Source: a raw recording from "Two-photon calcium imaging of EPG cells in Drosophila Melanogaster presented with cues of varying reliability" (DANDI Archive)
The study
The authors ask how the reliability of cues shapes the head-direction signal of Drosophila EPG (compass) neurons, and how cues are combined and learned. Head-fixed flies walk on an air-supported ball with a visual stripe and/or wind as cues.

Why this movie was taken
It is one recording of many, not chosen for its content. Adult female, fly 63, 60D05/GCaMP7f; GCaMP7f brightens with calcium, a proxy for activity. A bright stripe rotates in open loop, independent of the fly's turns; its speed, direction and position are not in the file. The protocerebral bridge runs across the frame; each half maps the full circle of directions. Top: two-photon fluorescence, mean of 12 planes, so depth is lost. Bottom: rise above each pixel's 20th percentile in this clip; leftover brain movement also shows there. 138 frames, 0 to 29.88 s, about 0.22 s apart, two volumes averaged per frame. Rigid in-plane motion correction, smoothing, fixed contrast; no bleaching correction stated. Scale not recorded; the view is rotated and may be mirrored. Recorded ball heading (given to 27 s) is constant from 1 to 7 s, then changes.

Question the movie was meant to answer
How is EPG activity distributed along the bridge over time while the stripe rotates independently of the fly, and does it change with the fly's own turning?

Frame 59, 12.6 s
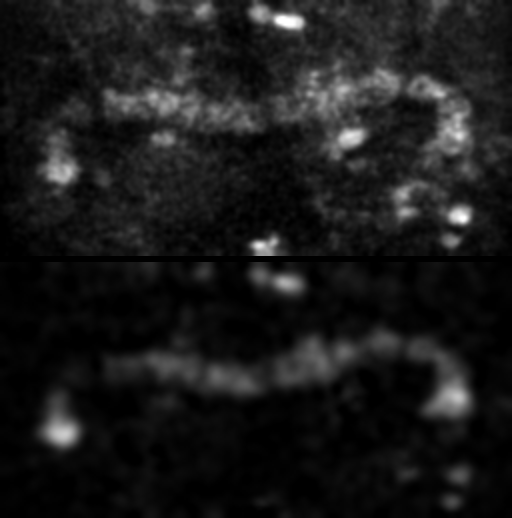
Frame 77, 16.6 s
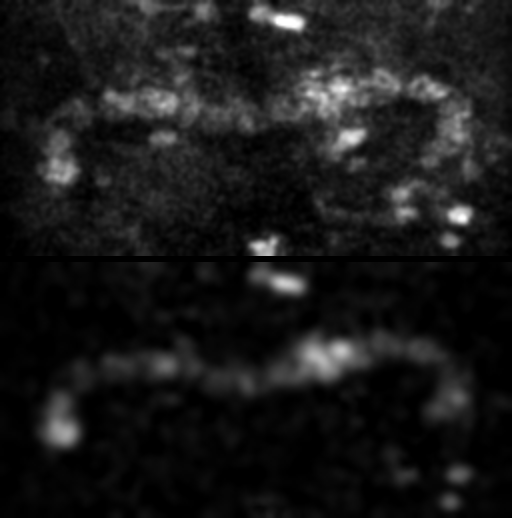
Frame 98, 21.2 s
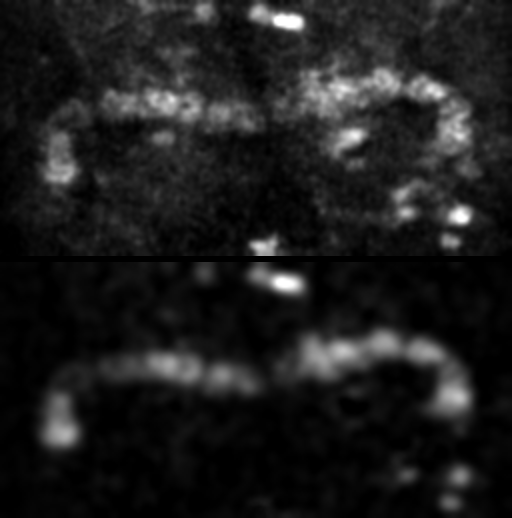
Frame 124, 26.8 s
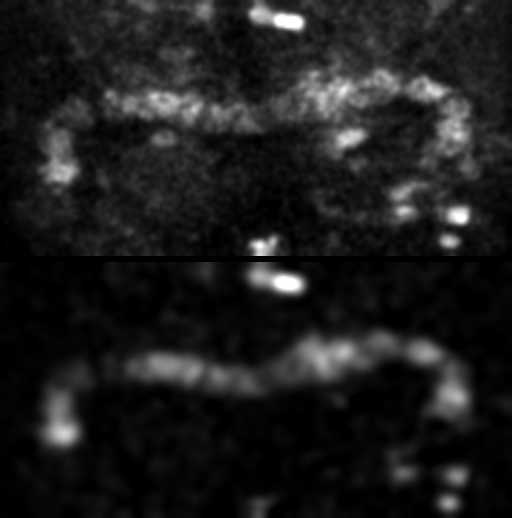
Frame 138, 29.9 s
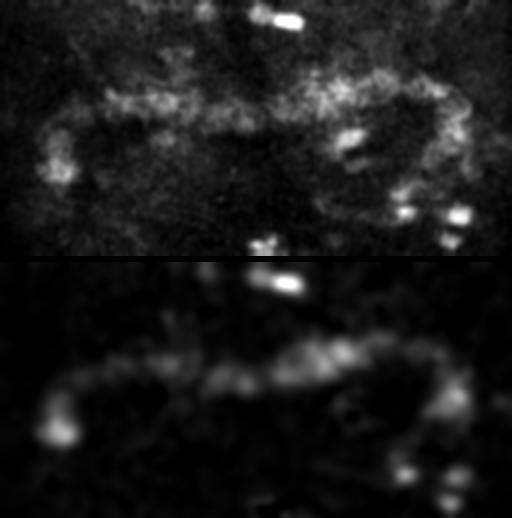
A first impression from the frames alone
The bump dwells at two roughly opposite headings and crosses quickly, instead of circulating evenly. Seen: after 8 s the kymograph shows square-edged on periods of about 1.1–1.2 s separated by about 0.7 s gaps, and the frames show two recurrent paired patterns with brief broad patterns between. A bump moving evenly at one turn per 1.9 s should spend similar time at every glomerulus. Inference: the ring may have two preferred headings, from uneven visual input weights, a stripe invisible for part of its circuit, or a visual map disputed by another cue. Because the study concerns cue learning, a map shaped by earlier experience is possible. Frame averaging and GCaMP7f decay sharpen the contrast between dwell and crossing but should not create two fixed places.

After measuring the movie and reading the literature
Fly compass alternates between two opposite directions
In one fly watching a bar meant to circle it steadily, the brain's compass signal mostly held one of two roughly opposite positions and switched between them in a few tenths of a second, in all three recordings opened from that fly; a second fly showed this partly and a third only weakly.

The decisive test, bump position against stripe angle in unaveraged volumes at several speeds and in both directions, cannot be run: the stripe's angle is not in the files and only averaged frames are available. What follows describes the bump, not its cause.

The compass cells should carry one bump of activity that slides around the ring as a landmark moves. Here it goes round once every 1.90 s but not evenly. The middle glomeruli of both bridge halves come on and go off together, then the outer-left and inner-right glomeruli take over. In this movie 97% of responding pixels lie in two phase groups half a cycle apart. The first reader saw this correctly, with refinements: dwells are unequal (about 1.1 s and 0.55-0.8 s), and only the first plateau is flat; the second group drifts in sequence. The longer dwell also belongs to the group covering more of the ring.

Averaging does not readily explain it. The clip is the whole recording. Steady rotation blurred by indicator decay and frame averaging stays a smooth wave. With jitter and unequal sampling, 200 simulations give a phase concentration of at most 0.51, against 0.76, 0.67 and 0.75 in fly 63's three movies. Merging of neighbouring glomeruli by the 12-plane mean was not tested.

Fly 63 shows it in 3 of 3 movies. Fly 30, at the same period, is much more graded (0.33). Fly 64, at half the speed, is intermediate (0.53, barely beyond the null), and one standing-wave index puts it level with fly 63's weakest movie (0.89 vs 0.88). So the strong form is one fly in three. It is present faintly while fly 63 stands still.

Some measurements speak against a strict two-state switch: a third pattern improves the fit to 92%, crossing frames are fitted less well than plateaus in two of the three movies, one movie overlaps the null on another measure, and the plateaus seem to shift near a large turn at 23-24 s. Flip and fast glide cannot be told apart at 0.22 s.

My explanation, an uneven stripe-to-compass map sharpened by competition, is inference. A stripe partly hidden by the holder or missing panel, or a speed limit near the fastest speeds used, remain possible. Prior learning is untested.

The source paper used such stripes for Extended Data Fig. 7 bottom, which I could not view. The nearest paper opened, a ring model, has discrete attractors and jumps beyond about 90 degrees. Two opposite dwelling positions under a circling landmark did not turn up, but key visual-map papers were inaccessible.

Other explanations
1. Stripe poorly seen for part of its circuit (head holder, rear field, one top-row panel missing on the fly's right, Methods): a physical route to the same unevenness. For: unequal dwells. Against: fly 30 is more even with nominally the same arena; one gap more naturally gives one long dwell. About 20%. 2. Fast-stimulus limit of the ring (jumps instead of flow). For: about 190 deg/s is near the fastest speeds listed. Against: fly 30 at the same period is nearer to travelling, and fly 64 at half speed is still partly clustered. About 15% as main cause. 3. Uneven glomerular sampling, 12-plane and two-volume averaging, indicator decay. Decay, frame averaging and ROI spacing fail in simulation under assumed parameters; merging of neighbours by depth averaging was not tested. About 10%; for fly 64 it is a serious rival. 4. Stripe itself moved unevenly in this fly's sessions: cannot be excluded from the files; Methods give set speeds. About 5%.

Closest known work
Nearest opened: PMC9286743: ring model with discrete attractors; bump shifts change from smooth to jumps at about 90 deg, said to match Kim et al. 2017. Same kind of dynamics, but evoked by abruptly moved stimuli and with one attractor per cell. What is left as new: two near-antipodal dwelling positions under a cue meant to circle steadily, in one fly. PMC12321575 (opened): same dataset, learned weights, individual differences; no two-position dwelling in the text read. PMC12724720 (opened, passages): bump-cue offset is plastic; no two-state tracking in those passages. PMC9584540 (opened, passages): bump-network theory. PMC11446847 (opened, passages): anatomy of the visual pathway. Fisher 2019 and Kim 2019 are leads from memory that could not be opened.

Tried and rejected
Even rotation with decay and two-volume averaging: makes no two groups. Jitter and uneven ROI spacing: maximum bin R2 0.51, below fly 63 (0.67-0.76), but fly 64 (0.53) barely exceeds it; the PC ratio does not exclude this null for 15982055. My first report compared pixel R2 0.93 with the bin-based null; corrected. Clipping of the bottom panel: repeated on the top panel, same result. Walking as necessary: same groups while still, though faint. Period against listed speeds: 189 deg/s lies between 180 and 200; fly 64 gives 94 against 90, so a clock error of about 5% is possible but unproven. True flip versus fast glide: not resolvable at 0.22 s. Glomerular bins are equal arc lengths, so decoded angles are approximate.

